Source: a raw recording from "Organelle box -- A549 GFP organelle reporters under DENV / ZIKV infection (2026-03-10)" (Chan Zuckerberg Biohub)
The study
Live human A549 lung adenocarcinoma cells, each well carrying one GFP-tagged organelle marker, were imaged in 3D under Dengue virus infection, Zika virus infection or no infection (two control wells). The collection allows an organelle's appearance to be compared across these conditions. With this marker there are 16 Dengue, 16 Zika and 31 control fields.

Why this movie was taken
It is one field of the Dengue-infected well, C2, not chosen for what it shows; it may be uneventful. Left, GFP-tagged H2BC21, a chromatin marker, as the archive's maximum projection, which may not span the cells' whole depth (gamma 0.7, fixed contrast; the brightest parts can saturate). Right, label-free phase of the same field, one plane only, reconstructed from brightfield. Spinning-disk confocal, 0.353 µm per pixel. Four frames, at 0, 6, 12 and 18 h after the first frame; filming began a few hours after virus was added, dose not given. No channel shows which cells are infected. Cells can move, divide or detach unseen between frames. Bleaching, drift and focus are uncorrected. Fields of one well may overlap and are not independent replicates.

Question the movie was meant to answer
What happens, if anything, to the nuclei, chromatin signal and cell shape over 18 h in a Dengue-infected well, and does it differ from the Zika and uninfected wells?

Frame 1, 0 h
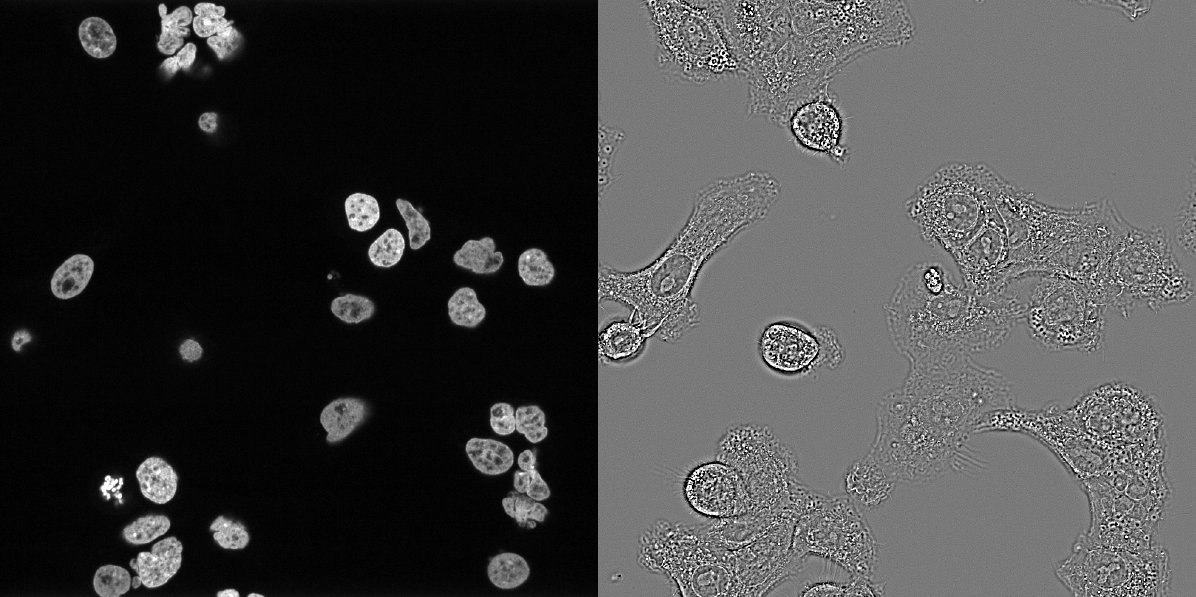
These A549 lung adenocarcinoma cells carry GFP-tagged H2BC21, a core histone H2B that packs into nucleosomes with the DNA, so its signal reports where chromatin lies and how densely it is folded. Dengue is an RNA virus that replicates on ER membranes in the cytoplasm. In other work, its NS5 and capsid proteins also enter nuclei, and capsid binds histones, so the experiment can ask whether infection alters chromatin, division or survival. Infected cells cannot be identified here, and with virus added hours ago this is not a pre-infection baseline.

Most cells are in interphase, spread flat in loose islands, with textured chromatin around dark holes that are mostly nucleoli. Several nuclei are lobed or indented, and some lobed pieces sit in tight clusters, perhaps multilobed or multinucleate cells; such irregularity is common in cancer lines and is not evidence of infection. At the lower left, one cell has rounded for mitosis: its chromatin is condensed into a bright, irregular cluster, probably prometaphase, while fine retraction fibres still tether it. Three other round cells contain small, uncondensed or uneven nuclei, so they are probably detaching, stressed or freshly divided rather than mitotic. A refractile body with tiny chromatin specks among the central cells is probably the remnant of a dead cell.

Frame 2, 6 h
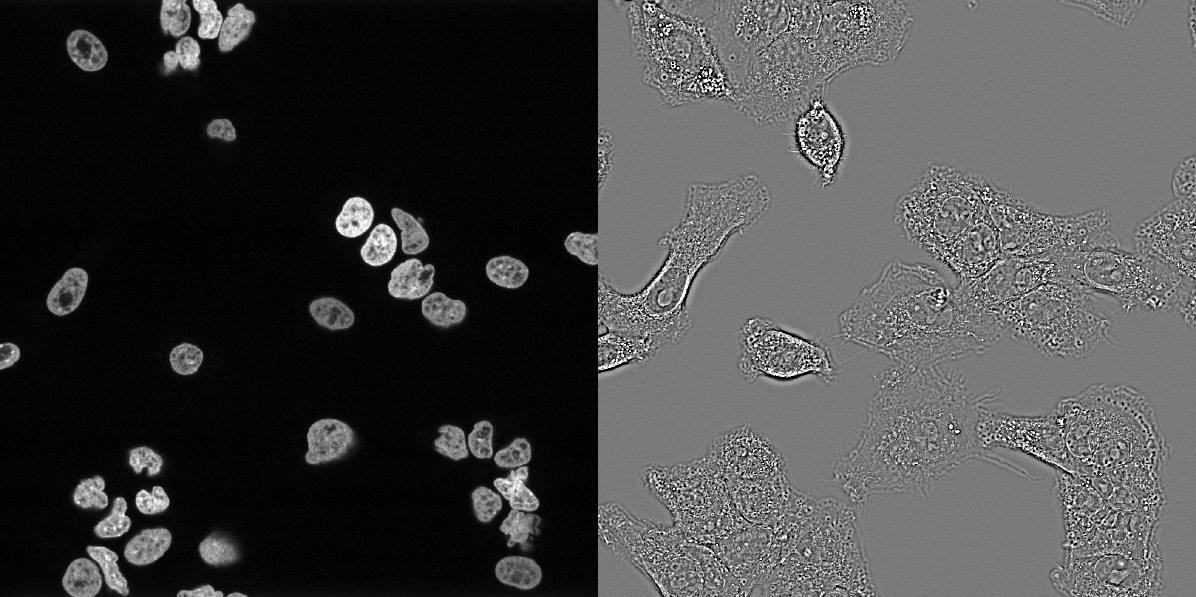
The cells kept growing and crawling over these 6 h, with no sign of widespread death. The prometaphase cell has left mitosis: its condensed cluster is gone and the rounded cell has flattened. The large, bright interphase nucleus beside it has gone too, and four small, lobed nuclei of similar size, each roughly 110-130 µm², now lie where those two cells were. Two divisions explain this most simply, the second begun and finished unseen, and they match the island's gain of about two nuclei; migration cannot be excluded. The lower-right island also seems to have gained a nucleus.

The three other round cells have flattened or elongated, and the two fully in view have larger nuclei, one up by about 40% and the other nearly doubled to about 114 µm². This weakens my suggestion that they were detaching; respreading, perhaps after division, fits better, because a nucleus flattens and widens with its cell. The dead-cell remnant has lost its visible chromatin specks, perhaps through degradation or engulfment by the cell beneath.

Nuclei in the central island drew closer together as cells migrated. Interphase chromatin keeps its texture and nucleolar holes, and the lobed cluster persists. Any Dengue effect is not evident, though early infection could be silent in this marker.

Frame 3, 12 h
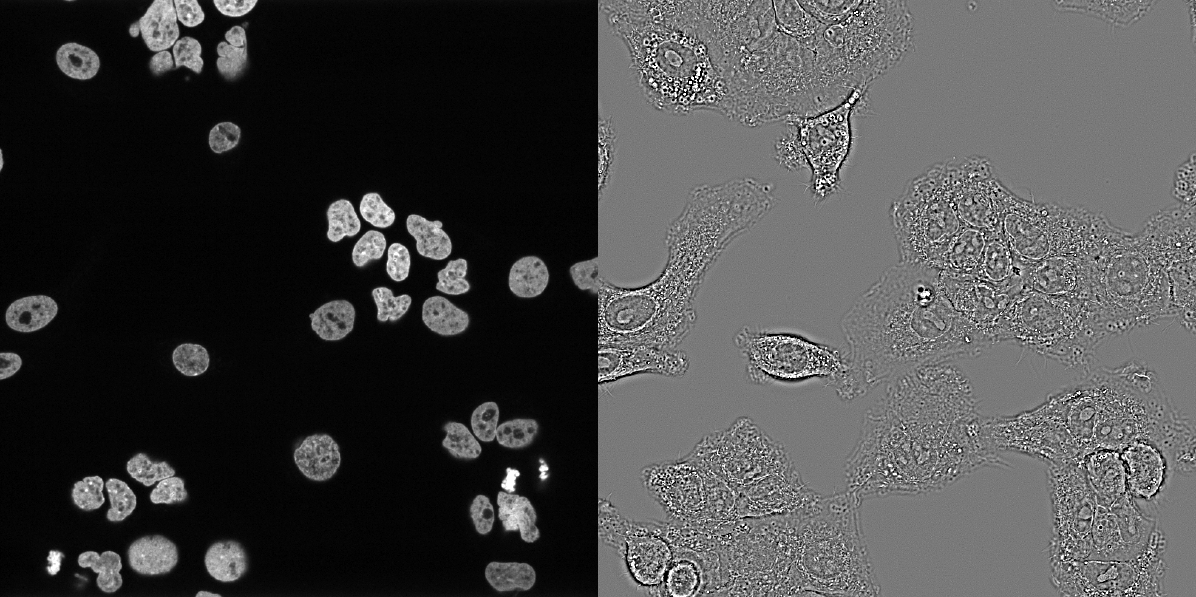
Division, not death, dominated this interval. In the central island, the two brightest nuclei have been replaced by four smaller bright ones, and an indented neighbour by two small lobed nuclei. This fits three completed divisions, each sharing the tagged histone between daughters. Some lobed nuclei that I read as possibly multilobed may therefore be young daughters whose envelopes have re-formed around uneven chromatin.

In the lower-right island, one bright lobed cluster has gone, and near its place two abutting round cells each hold a compact, very bright chromatin mass, probably sisters in telophase. The masses look unequal, through tilt or perhaps missegregation. A similar pair has rounded up at the lower left, replacing a round interphase nucleus. One partner shows a bright condensed mass and the other only a dim streak, probably the rest of its chromatin lying mostly outside the projected depth. Apoptotic condensation is a less likely alternative.

In the upper-left island, the cell rich in refractile vesicles or droplets, which already had them at 0 h, now carries them as a ring around its nucleus rather than clustered toward its edge. It has redistributed them rather than clearly made more, so they need not reflect infection. Overall, the field shows no Dengue block to division, though the dividing cells may be uninfected.

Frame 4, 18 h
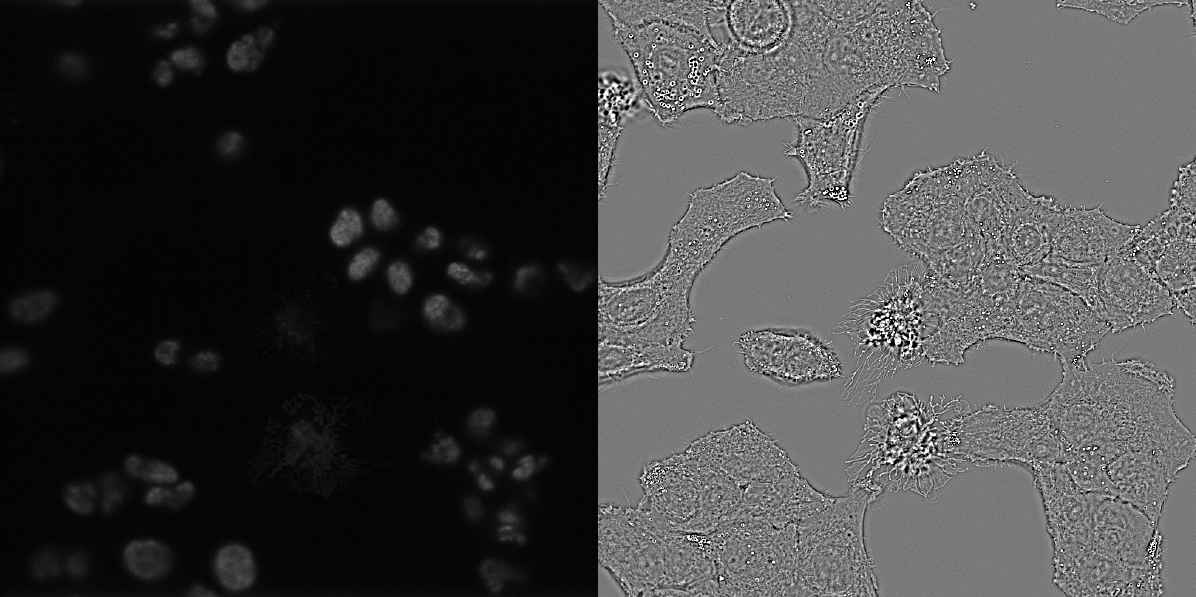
Cell death has probably now appeared, while the divisions seen at 12 h have run to completion. Two cells that were flat at 12 h, the one beneath the old dead-cell remnant and its large-nucleus neighbour below, have collapsed into dark, granular bodies ringed by retraction fibres. Their distinct nuclei are gone, leaving only faint signal over body and fibres, perhaps autofluorescence or leaked histone-GFP. This fits apoptosis or another lytic death; their chromatin may also have lifted out of the projection. A third such body lies at the upper-left edge. Late Dengue cytopathic damage is plausible, but infection is unmarked and background death possible.

Both round pairs have flattened, and no nucleus there still stands out as a bright compact mass, supporting completed mitosis over apoptosis. The isolated spindle-shaped cell now shows two chromatin bodies about 14 µm apart, perhaps recent division or binucleation. A cell in the upper island has rounded, possibly for mitosis, but its chromatin is not resolved. The vesicle-rich cell survives.

Nuclei everywhere are blurred and roughly sevenfold dimmer. Focus can explain the blur but probably not all the dimming: in two other Dengue fields nuclei also dim four- to fivefold at this time while staying sharp, and part of each phase image fades too. An optical fault in this well is likelier than chromatin loss, and late chromatin changes cannot be judged.

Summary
H2BC21 packs into nucleosomes, so its GFP signal follows chromatin as A549 cells cycle, divide and die. At 0 h most cells were flat and in interphase, with textured chromatin around nucleoli. One lower-left cell was probably in prometaphase. By 6 h it had flattened, and four small, lobed nuclei stood where it and a large bright neighbour had been, which fits two divisions; three other rounded cells had spread or elongated, which fits rebuilding adhesion. By 12 h, extra nuclei in the central island fitted about three more completed divisions. Two round pairs carried condensed chromatin, though one lower-left partner showed only a dim streak. By 18 h both pairs had flattened and lost their bright compact masses. In the same interval two neighbouring flat cells collapsed into granular bodies ringed by retraction fibres, probably dying, and a third such body appeared at the upper-left edge. Cells thus kept dividing through at least 12 h and finished those divisions afterwards, while visible cell collapse came late. Infection status is unknown for every cell.

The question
This movie answers partly. The 0, 6 and 12 h frames show ordinary interphase texture, nucleoli preserved, and division with re-formed nuclei, so they show no field-wide chromatin change or block to mitosis. Cell shape changed through spreading, crawling and mitotic rounding, and between 12 and 18 h through collapse of two cells. That could be Dengue cytopathic damage, background death or stress. The 18 h nuclei are blurred and about sevenfold dimmer. Two other Dengue fields also dim four- to fivefold then, with sharp nuclei and partly faded phase images, while two uninfected fields and one Zika field keep nearly full brightness. An optical fault in the Dengue well is therefore likelier than a viral loss of histone, though the movies cannot prove it, and any 18 h comparison of brightness is confounded. In those sampled fields, interphase texture to 12 h looked similar in all conditions and mitotic cells occurred in each. No fibre-ringed, nucleus-less bodies appeared in the uninfected fields, but none were evident in the other two Dengue fields either, where part of the late phase image was lost; one Zika field held a granular cell that kept its nucleus. So few fields cannot show that Dengue differs from Zika or control. That needs counts across all fields, grouped by well, and preferably replicate wells.

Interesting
1. The two collapsed cells were neighbours, and one had carried or covered a dead-cell remnant through 12 h. Local viral spread, a shared death signal or chance could explain this. Confidence is high in the collapse, low in any link. Image every 10 minutes with a caspase reporter and membrane-integrity dye, then stain for Dengue NS3.

2. One upper-left cell was rich in vesicles from 0 h, and by 12 h they ringed its nucleus. They could be lipid droplets, which Dengue capsid binds and which roughly tripled in infected BHK cells at 48 h [PMC2760139], or swollen endosomes or lysosomes. Their early presence, without a clear increase, weakens the case for a late infection effect. Confidence is high in the vesicles, low in their identity. Test with BODIPY, LAMP1 and viral antigen staining, including control cells.

3. The isolated spindle-shaped cell had one nucleus through 12 h but two chromatin bodies, about 14 µm apart, within one apparent outline at 18 h. Failed cytokinesis, recent division or nuclear fragmentation are possible. Confidence is moderate in the two bodies, low in the cause. Test with frequent 3D imaging, membrane and lamin markers, and comparison of binucleation rates with controls.

